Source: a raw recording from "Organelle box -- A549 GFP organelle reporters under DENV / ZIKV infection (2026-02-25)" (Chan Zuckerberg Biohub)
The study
Live human A549 lung adenocarcinoma cells, each well carrying one GFP-tagged organelle marker, were imaged in 3D every 6 h on a spinning-disk confocal in two uninfected wells, one dengue-virus well and one Zika-virus well per marker.

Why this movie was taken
It is one of 9 fields from the dengue well (C5) with GFP-tagged GOLGA2, a Golgi marker; Zika (D5) and uninfected (A5, B5) fields allow comparison. Nobody chose it for what it shows. Left panel: GFP, the archive's maximum projection, which may not span the whole cell depth, shown with gamma 0.7 and fixed contrast; the brightest parts can saturate. Right panel: label-free phase of the same field, one plane. Four frames, at 0, 6, 12 and 18 h after the first; filming began a few hours after virus was added, exact time and dose not given. 0.352 µm per pixel. Only a minority of cells appear to carry the tag, and no channel reports which cells are infected. Cells can move, divide or detach unseen between frames. Bleaching, drift and focus are uncorrected. Fields of one well may overlap and are not independent replicates.

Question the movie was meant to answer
Do the Golgi marker's distribution and brightness, and the cells' shape and number, change over 18 h in a dengue-exposed well, and if so how?

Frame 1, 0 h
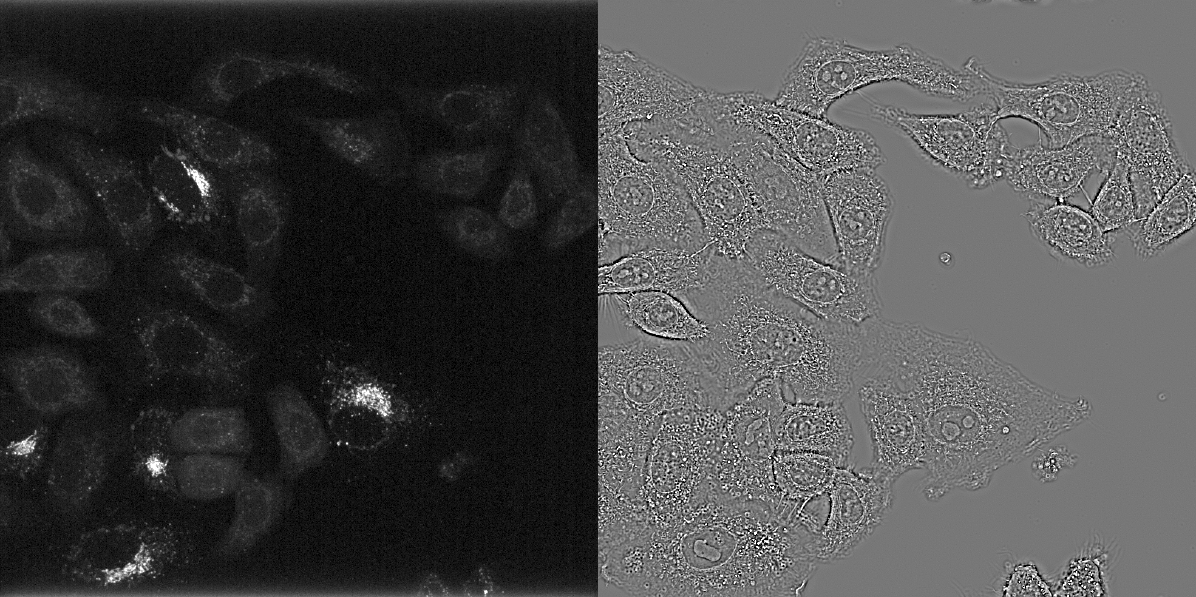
These A549 lung epithelial cells sort newly made proteins through the Golgi, where GOLGA2 (GM130), a cis-side matrix protein, helps tether vesicles arriving from the ER and link the stacks into a ribbon. In other mammalian cells, dynein gathers that ribbon along microtubules beside the nucleus. Dengue is known to replicate on remodelled ER membranes and bud into the ER lumen; its particles then cross the Golgi, where their glycans are processed and furin cleaves prM. The experiment asks whether this traffic, or the cell's response to infection, alters the Golgi or costs cells.

At this early stage, the Golgi is still gathered beside the nucleus in the five or so strongly tagged cells. One holds a tight cluster, while the large spread cell at the sheet's free edge has a broad cap of puncta. Another has a long ribbon along one side of its nucleus and a smaller patch opposite, so the starting architecture already varies. The remaining cells show only faint, mostly perinuclear signal, probably weak expression or autofluorescence, so their Golgi cannot be judged reliably. Most cells are flat and attached, with clear nuclei and nucleoli, and show no widespread rounding. None can be called infected or uninfected from these images.

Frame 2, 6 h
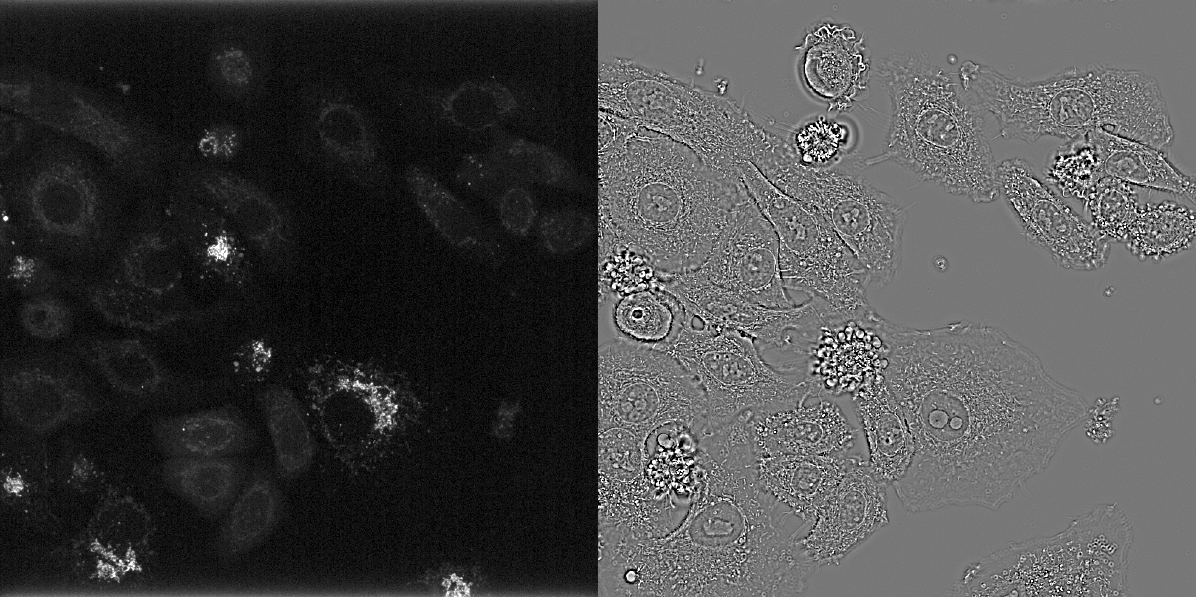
Cells have begun to die, and attached cells fall from about 30 to 24, although some may have left the field. About five have collapsed into clusters of blebs, a form typical of apoptosis, in which caspase-activated actomyosin contraction drives blebbing. Two more have rounded up and could be dying or preparing to divide. One blebbed body carries GOLGA2 as separate bright blobs, so its Golgi has probably broken up; it may be the tightly clustered tagged cell, which is no longer in its place. In other cells, caspases cleave golgins and GRASP65. Fainter specks in the other bodies may be weak tag or autofluorescence concentrated by shrinkage.

Among surviving tagged cells, the Golgi is being rearranged rather than lost. The large edge cell's cap now forms a looser arc around its nucleus, its spread growing from about 5.7 to 7.6 µm (root-mean-square radius). The lower tagged cell's ribbon has become a ragged cluster, while a compact cluster probably belongs to the former long-ribbon cell, which has moved. Migration alone could do this.

Dengue is one possible cause of the deaths, but this is early: other A549 work found only 4–16% death at 48 h (PMC3817122). Background turnover fits poorly, because another field of this well has about as many blebbed bodies and three fields from the two uninfected wells show none clearly. Handling of this one well remains possible.

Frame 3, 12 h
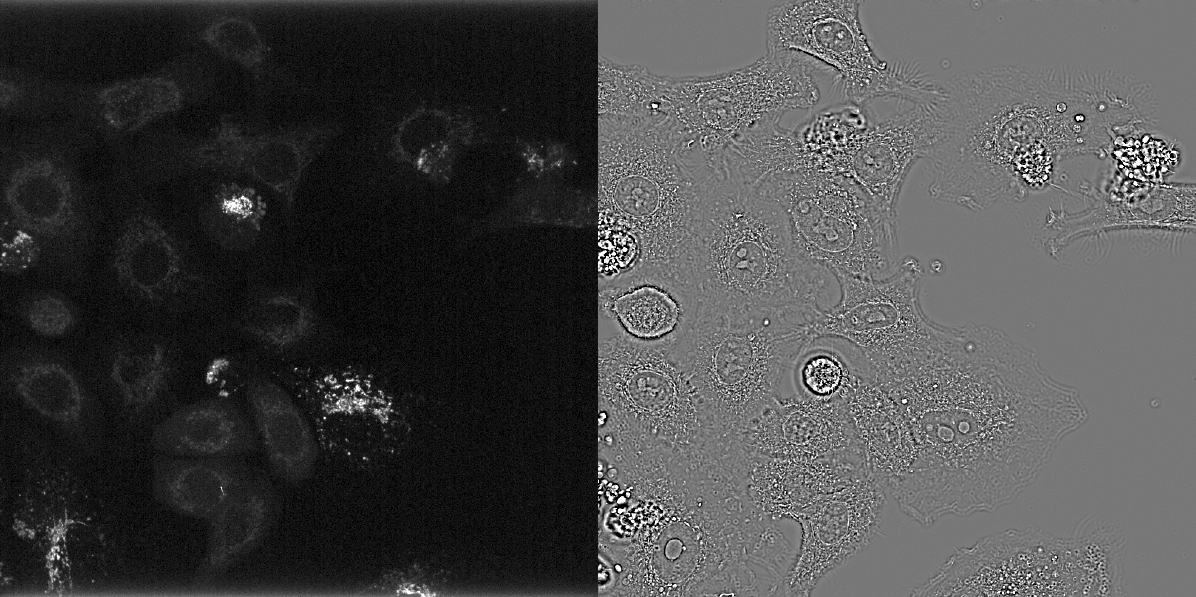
Death and cell loss continue, but the sheet still holds together. Attached cells fall from about 24 to 20, most clearly in the group along the upper free edge, yet the survivors spread so that covered area barely changes. About five blebbed bodies remain, some probably the same corpses; that upper group, which had one, now has two. The GOLGA2-carrying corpse has probably condensed into a smooth, compact body with its marker in a crescent, late apoptotic shrinkage. Another blebbed cluster with GOLGA2 specks overlaps a spread cell beside its nucleus. It may be stuck on top or engulfed, so those specks need not be that cell's own Golgi. Of the two rounded cells, one is still rounded, arguing against ordinary mitosis; the other is gone, and may have respread, divided, moved or died.

The large edge cell stays spread, but its Golgi arc has opened into about 40 separate pieces, against about 16 before, with little change in overall radius (about 8 µm). This suggests partial ribbon unlinking. The lower tagged cell's Golgi is drawn out into long strands with outlying puncta, while another cell's remains compact. Dispersal therefore varies from cell to cell and cannot be tied to dengue here; some large uninfected cells also hold Golgi spread over 7–9 µm, though in fewer pieces, and migration or tag overexpression could contribute.

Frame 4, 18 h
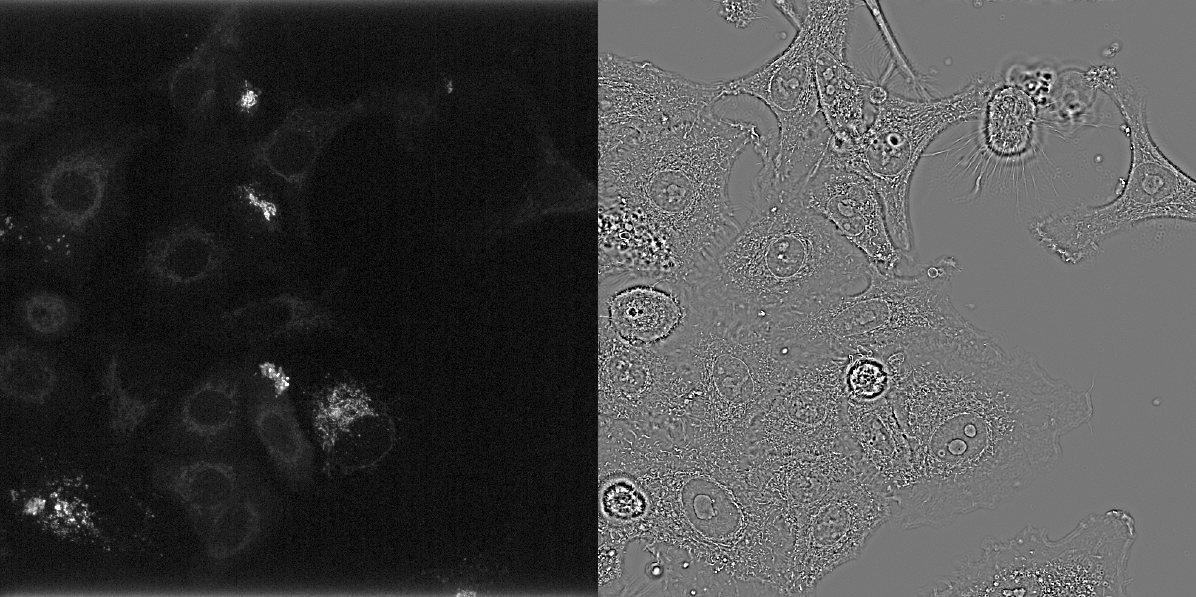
Golgi dispersal proves partly reversible here rather than a steady breakdown. The large edge cell has drawn its clumps and outlying puncta back into one patch beside its nucleus, its radius shrinking from about 8 to 6 µm. The patch stays fine-grained and carries about half its earlier signal, so regathering does not show that the ribbon has relinked. The lower tagged cell stays scattered, with a shrunken corpse beside it contributing its largest clump. Two compact Golgi now sit in flat cells nearly 40 µm apart where one stood before. Each holds roughly half the earlier Golgi's signal, which suggests division with the Golgi shared between daughters; arrival of a tagged cell remains possible, since no mitosis was caught.

Death stays patchy. The GOLGA2-carrying corpse keeps its marker while shifting, probably pushed by neighbours. The spread cell under the speckled corpse appears to have contracted, leaving retraction fibres, which fits mitotic rounding or early death. A GOLGA2 speck now lies with the adjacent blebbed debris, supporting a corpse origin. Several blebbed bodies have gone, perhaps detached or cleared.

Attached cells stay near 20, most of them flat. This field shows no uniform Golgi loss or collapse attributable to dengue.

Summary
A549 cells process secretory and membrane proteins in the Golgi, where GOLGA2 helps tether incoming vesicles and link stacks. Dengue particles are known to use this route, giving infection a plausible way to disturb it.

At 0 h, the few strongly tagged cells held their Golgi beside the nucleus, as clusters, a ribbon or a broad cap, and most of the sheet was flat. By 6 h, about five cells had become blebbed, probably apoptotic bodies, and two had rounded. One corpse carried fragmented GOLGA2; by 12 h it had probably condensed, and it still held its marker at 18 h. Attached cells fell from about 30 at 0 h to 24 at 6 h and 20 at 12 and 18 h, while survivors spread to keep about the same area covered. The large edge cell's Golgi loosened at 6 h, broke into clumps and scattered puncta at 12 h, then regathered as a finer, dimmer patch by 18 h. The lower tagged cell's Golgi became ragged, then stranded and scattered, whereas other Golgi stayed compact. One compact Golgi was probably shared between two daughters by 18 h. Golgi architecture therefore varied by cell, and its spread was at least partly reversible.

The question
Partly. GOLGA2 distribution changed, but not in one direction: the edge cell dispersed at 6–12 h and regathered at 18 h, the lower cell remained scattered at 12–18 h, and compact Golgi persisted. Summed bright GOLGA2 signal fell by about a third, partly because tagged cells were lost; it also fell by about a quarter in one uninfected field, so bleaching, focus or turnover could explain much of it. Shape changed in a minority, with blebbing or rounding from 6 h, while most survivors stayed flat. Attached cells fell by about a third, an approximate count that includes cells crossing the border. Three fields from the two uninfected wells showed no clear blebbed corpses, and their sheets filled in. A second field of this dengue well had several corpses from 6 h, and one Zika field had a few. The extra death therefore belongs to this well, or at least to these two fields of it, and dengue is a reasonable candidate. With infection unmarked and only one dengue well, handling or other well differences cannot be excluded. Spread Golgi also occurred in some uninfected cells, so Golgi dispersal cannot be assigned to dengue.

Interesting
1. The edge cell's Golgi lay on the free-edge side of its nucleus at 6 h but on the sheet side at 18 h, swinging about 90° while its outer tip barely moved. Its pair of nucleoli turned about 65° the same way, so nucleus and Golgi may have rotated together, perhaps with the centrosome. Moderate confidence in the shared turn, low in the cause. Test: image centrosome, microtubules and chromatin every few minutes, then stain for viral antigen.

2. One small cell at the sheet's left side, already thick and spindle-shaped at 0 h, was rounded at 6, 12 and 18 h without visibly dividing or blebbing. It held dark round inclusions at 6 and 18 h. It may be weakly adherent, stressed or arrested rather than in ordinary mitosis. Moderate confidence, assuming it is the same cell. Test: faster imaging with DNA, caspase and adhesion reporters.

3. The GOLGA2-bearing corpse stayed among living neighbours for about 12 h, which could mean slow clearance. Corpse signal could also mimic Golgi fragmentation. Fairly confident it persisted, though it moved between frames; engulfment is unknown. Test: 3D imaging with membrane and lysosome markers, in infected and uninfected wells.

